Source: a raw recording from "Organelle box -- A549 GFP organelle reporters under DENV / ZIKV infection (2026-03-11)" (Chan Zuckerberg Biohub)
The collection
Live A549 human lung adenocarcinoma cells, each well carrying one GFP-tagged organelle marker, were imaged in 3D every 6 h on a spinning-disk confocal under four conditions: two uninfected replicate wells, Dengue virus and Zika virus. With this marker there are 17 uninfected fields (wells A6, B6), 9 Dengue (C6) and 9 Zika (D6).

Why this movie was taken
It is one uninfected control field, well B6, not chosen for what it shows. Left: GFP-tagged GOLGA2, a Golgi apparatus marker, as the archive's maximum projection, which may not span the cells' whole depth. Right: label-free phase of the same field, one plane. 0.353 µm per pixel. Only 4 frames, at 0, 6, 12 and 18 h after the first, so cells can move, divide or detach unseen between frames. Fluorescence is reduced in size and shown at fixed contrast with gamma 0.7; the brightest parts can saturate. Bleaching, drift and focus are uncorrected. No nuclear or membrane channel is shown. Fields of one well may overlap and are not independent replicates.

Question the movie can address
In uninfected cells, how do the GOLGA2 signal and the cells' shape, number and position compare across the four time points, as a reference for the infected wells?

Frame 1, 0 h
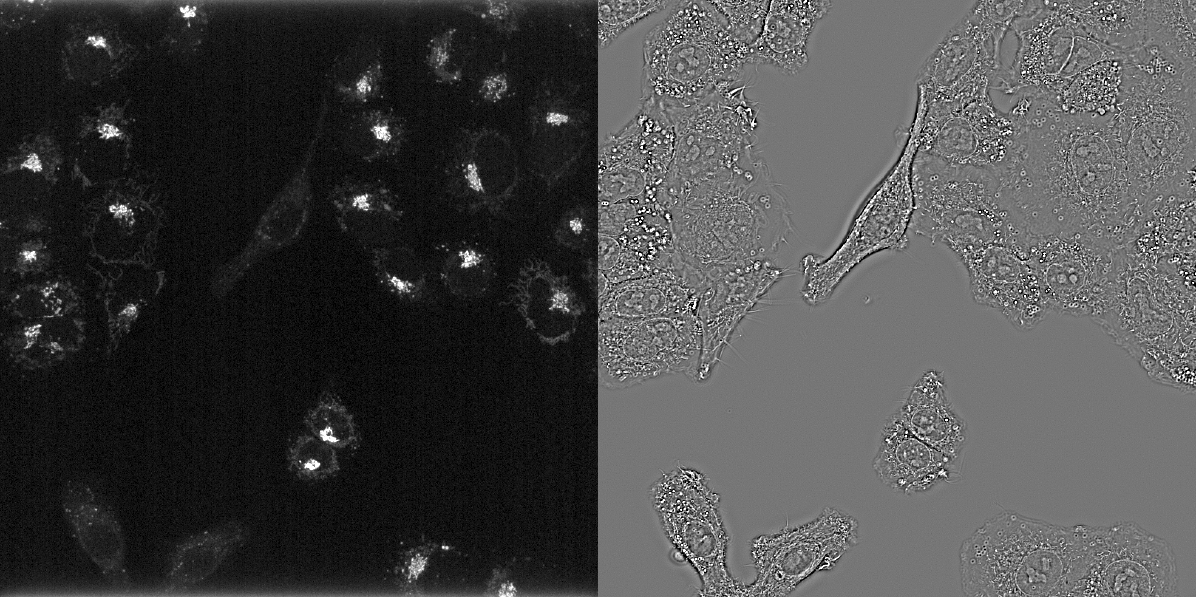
These A549 lung carcinoma cells sort and ship newly made proteins and lipids through the Golgi, marked here by GFP-tagged GOLGA2 (GM130). From other work, GOLGA2 sits on the cis face, where it helps tether vesicles arriving from the ER and link stacks into a ribbon; dynein and microtubules gather that ribbon near the centrosome. Dengue and Zika replicate on ER membranes and mature through the Golgi, so this uninfected field shows how much Golgi shape and cell behaviour vary without virus.

At 0 h most cells hold one compact, granular Golgi beside the nucleus, as expected of interphase cells with an intact ribbon. A few have a looser cluster of puncta, so some dispersal exists without infection. Some cells also carry a faint branching network around the nucleus, perhaps mitochondria or ER, from mistargeted tag or autofluorescence. Three elongated cells at or near the open space show only dim, diffuse signal, though phase shows them spread and attached; they probably express little tagged protein, so they are weak evidence for Golgi loss.

The cells form two flat epithelial sheets, rich in refractile granules, around a cell-free gap. Inside it, two small adjoining cells, each with its own compact Golgi, may be recent daughters.

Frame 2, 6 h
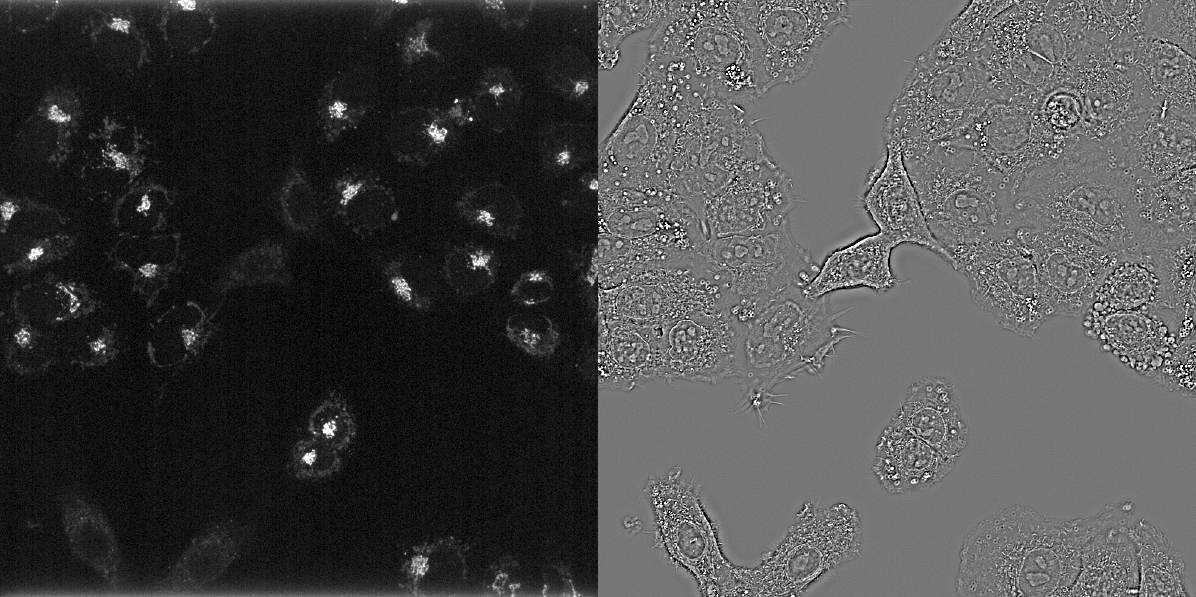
Proliferation probably drove the clearest changes over these six hours, while most cells kept a compact juxtanuclear Golgi. The dim, elongated cell, whose tip lay about 7 µm short of the left sheet at 0 h, has given way to two smaller, touching cells, both dim, so it most likely divided and both daughters inherited its low marker level. They already span the gap as a thin chain: one holds the right sheet and the other's tip meets the left sheet's margin.

In the left sheet, two more cells were each replaced by an adjoining pair with one compact Golgi apiece, probably two further divisions. One had its GOLGA2 in two clusters at 0 h; in other cells the ribbon is cut into separate stacks in G2 (PMC4679863), so the split may have been preparation for mitosis. The cell beside it still holds a stretched, scattered Golgi.

At the edge of the right sheet, two rounded, bead-rimmed cells occupy the place of one network-bearing cell and share its faint network, another probable division. In one, GOLGA2 lies at opposite sides of the nucleus, as twin Golgi do in telophase before they fuse (PMC4679863), so this could be normal reassembly.

Deeper in that sheet, a round, refractile body about 13 µm across holds only haze and a few bright puncta, perhaps a dying cell, though mitosis is possible. The isolated pair has barely moved.

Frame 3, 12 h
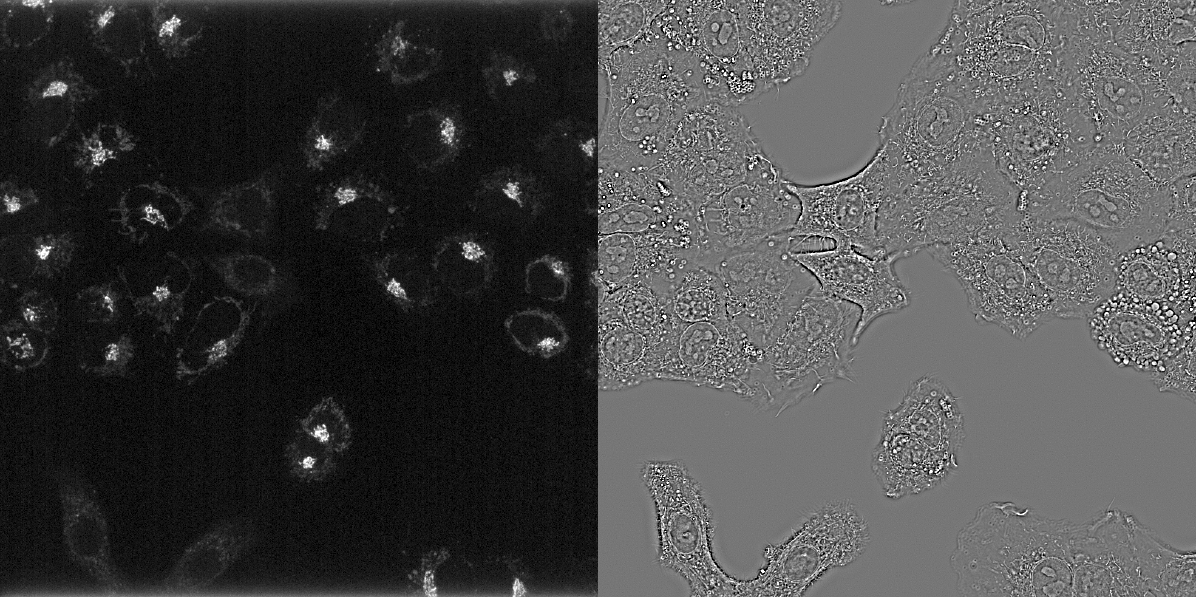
The two low-expressing daughters have broadened their chain into a bridge across the gap. Both now spread against the left sheet and the upper one lies broadly against the right, leaving only a slit between them, crossed by fine threads. Their smooth inward-curving free edges suggest contractile actin under tension between anchored contacts, though actin is unlabelled. Both stay dim but well spread, again favouring weak expression over Golgi loss.

In the left sheet, the cell with the stretched, scattered Golgi at 6 h has apparently been replaced by two cells with smaller Golgi on either side of its old position, so it probably divided unseen; a cell moving in is possible. Its earlier scatter would then fit the ribbon unlinking known from G2.

The twin GOLGA2 fragments at the right edge have become one juxtanuclear patch, supporting normal post-mitotic reassembly. Both cells there are still rounded and rimmed by refractile beads, no larger than at 6 h but brighter and more numerous. The beads could be surface blebs or internal droplets. In another uninfected well, a similarly beaded, rounded pair with scattered GOLGA2 gave way within six hours to flat cells with compact Golgi, so such a rim can accompany normal division.

The small round body is gone with no added Golgi nearby, so removal or displacement is likelier than division; coarse grains now lying over the adjoining nucleus may be engulfed remains. Elsewhere, Golgi stay mostly compact.

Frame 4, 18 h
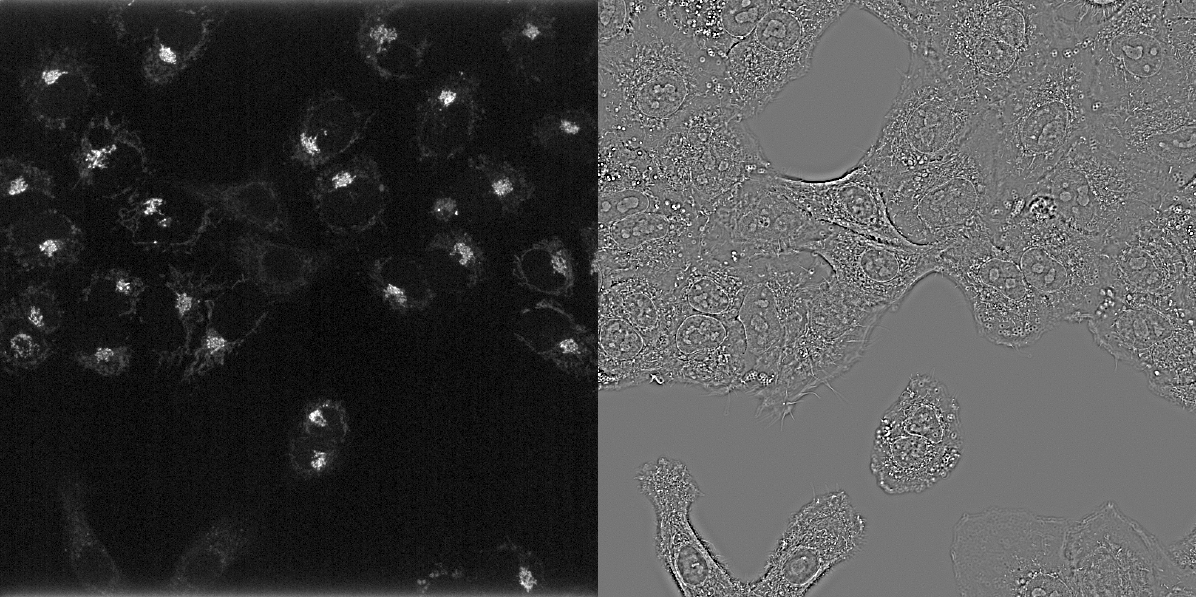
The bridge has matured into continuous epithelium. The two low-expressing daughters now lie directly against each other with the slit between them closed, and both reach the right sheet, leaving the open space on either side bounded by smooth, inward-curving edges. Spreading and new cell contacts probably did this, with contractile actin holding the arcs. The sheets have spread too: cell-free ground has shrunk from about 46% of the field at 0 h to 33%.

The two bead-rimmed cells at the right edge have lost most of their beads and flattened. Their faint perinuclear networks have opened into longer strands, as in the flat cell they replaced, while each keeps a compact Golgi. Rounding and beading were therefore reversible, probably a slow recovery after division rather than degeneration.

Within the right sheet, a round refractile body smaller than a neighbouring nucleus now shows haze and two bright puncta. All surrounding cells keep their Golgi, and its size argues against mitosis, so it is probably a dying cell or a fragment. It resembles the body seen at 6 h about 34 µm away, so it may be the same remains, displaced, rather than a second death.

The isolated pair stays put. Without virus, most cells keep compact Golgi through 18 h, though a few remain loose or broken up.

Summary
A549 cells route new proteins and lipids through the Golgi. In other work, GOLGA2 helps tether incoming vesicles and link stacks, while dynein and microtubules gather the ribbon near the centrosome. Here most cells kept one compact juxtanuclear Golgi from 0 to 18 h, with a few looser or broken up.

By 6 h the dim cell reaching across the gap had given way to two dim cells, most likely daughters, which already spanned it as a thin chain. They broadened by 12 h and formed a continuous bridge by 18 h, their smooth concave edges suggesting contractile actin. In the left sheet, two cells were replaced by pairs by 6 h and a third by 12 h, probably by division. At the right edge, another probable division left twin GOLGA2 patches at 6 h that were one patch by 12 h, consistent with post-mitotic reassembly. Those two cells were rounded and bead-rimmed at 6 and 12 h and flat by 18 h. Small refractile bodies at 6 and 18 h suggest occasional death, perhaps the same remains seen twice. The isolated pair stayed in place, and the two dim cells across the gap stayed attached.

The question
The movie answers this partly. All four frames show mainly compact GOLGA2 beside the nucleus, with some dispersed Golgi already at 0 h and no progressive loss. Most cells stay flat and attached, and cell-free ground falls from about 46% to 33% of the field. Divisions are inferred at 6 and 12 h, but bright GOLGA2 patches number about 26, 32, 28 and 26, so no lasting net rise is shown; cells crossing the field edge, dim cells, split Golgi and the lack of a nuclear marker prevent a firm cell count. Position changes most at the bridge. Infected wells should be judged on the fraction of dispersed Golgi, excluding weak expressers and allowing for dividing cells. One field with six-hour gaps cannot set the normal range, prove lineages or time any event. The isolated pair's GFP signal fell by about a third, so bleaching or focus may mimic marker loss.

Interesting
1. Low marker level appears heritable: the dim bridging cell was replaced by two dim cells, which stayed dim through 18 h, and another field of this well holds a cluster of dim neighbours. This could reflect a silenced or untagged lineage. Confidence is moderate for weak expression and low for the cause. Sort dim and bright cells, regrow them, genotype the tag and immunostain endogenous GOLGA2.

2. Some Golgi dispersal here may mark coming division. Two left-sheet cells with split or scattered GOLGA2 at 0 h were each replaced by two cells with smaller, gathered Golgi, one by 6 h and one by 12 h. In other work the ribbon is cut into stacks in G2 (PMC4679863). Confidence is low to moderate, from two cells with lineage inferred. Add a cell-cycle reporter and image every few minutes.

3. The right-edge pair's refractile beads were present at 6 and 12 h and largely gone by 18 h, while its faint network opened from rings into strands as the cells flattened. The beads could be membrane blebs after division, lipid droplets, swollen endolysosomes or lamellar bodies, which A549 cells can make (PMC7846596); the network could be mitochondria or ER. Confidence in reversibility is moderate, since the same cells are probably, not certainly, followed. Use membrane, lipid, lysosome and mitochondrial dyes, with untagged cells as control.

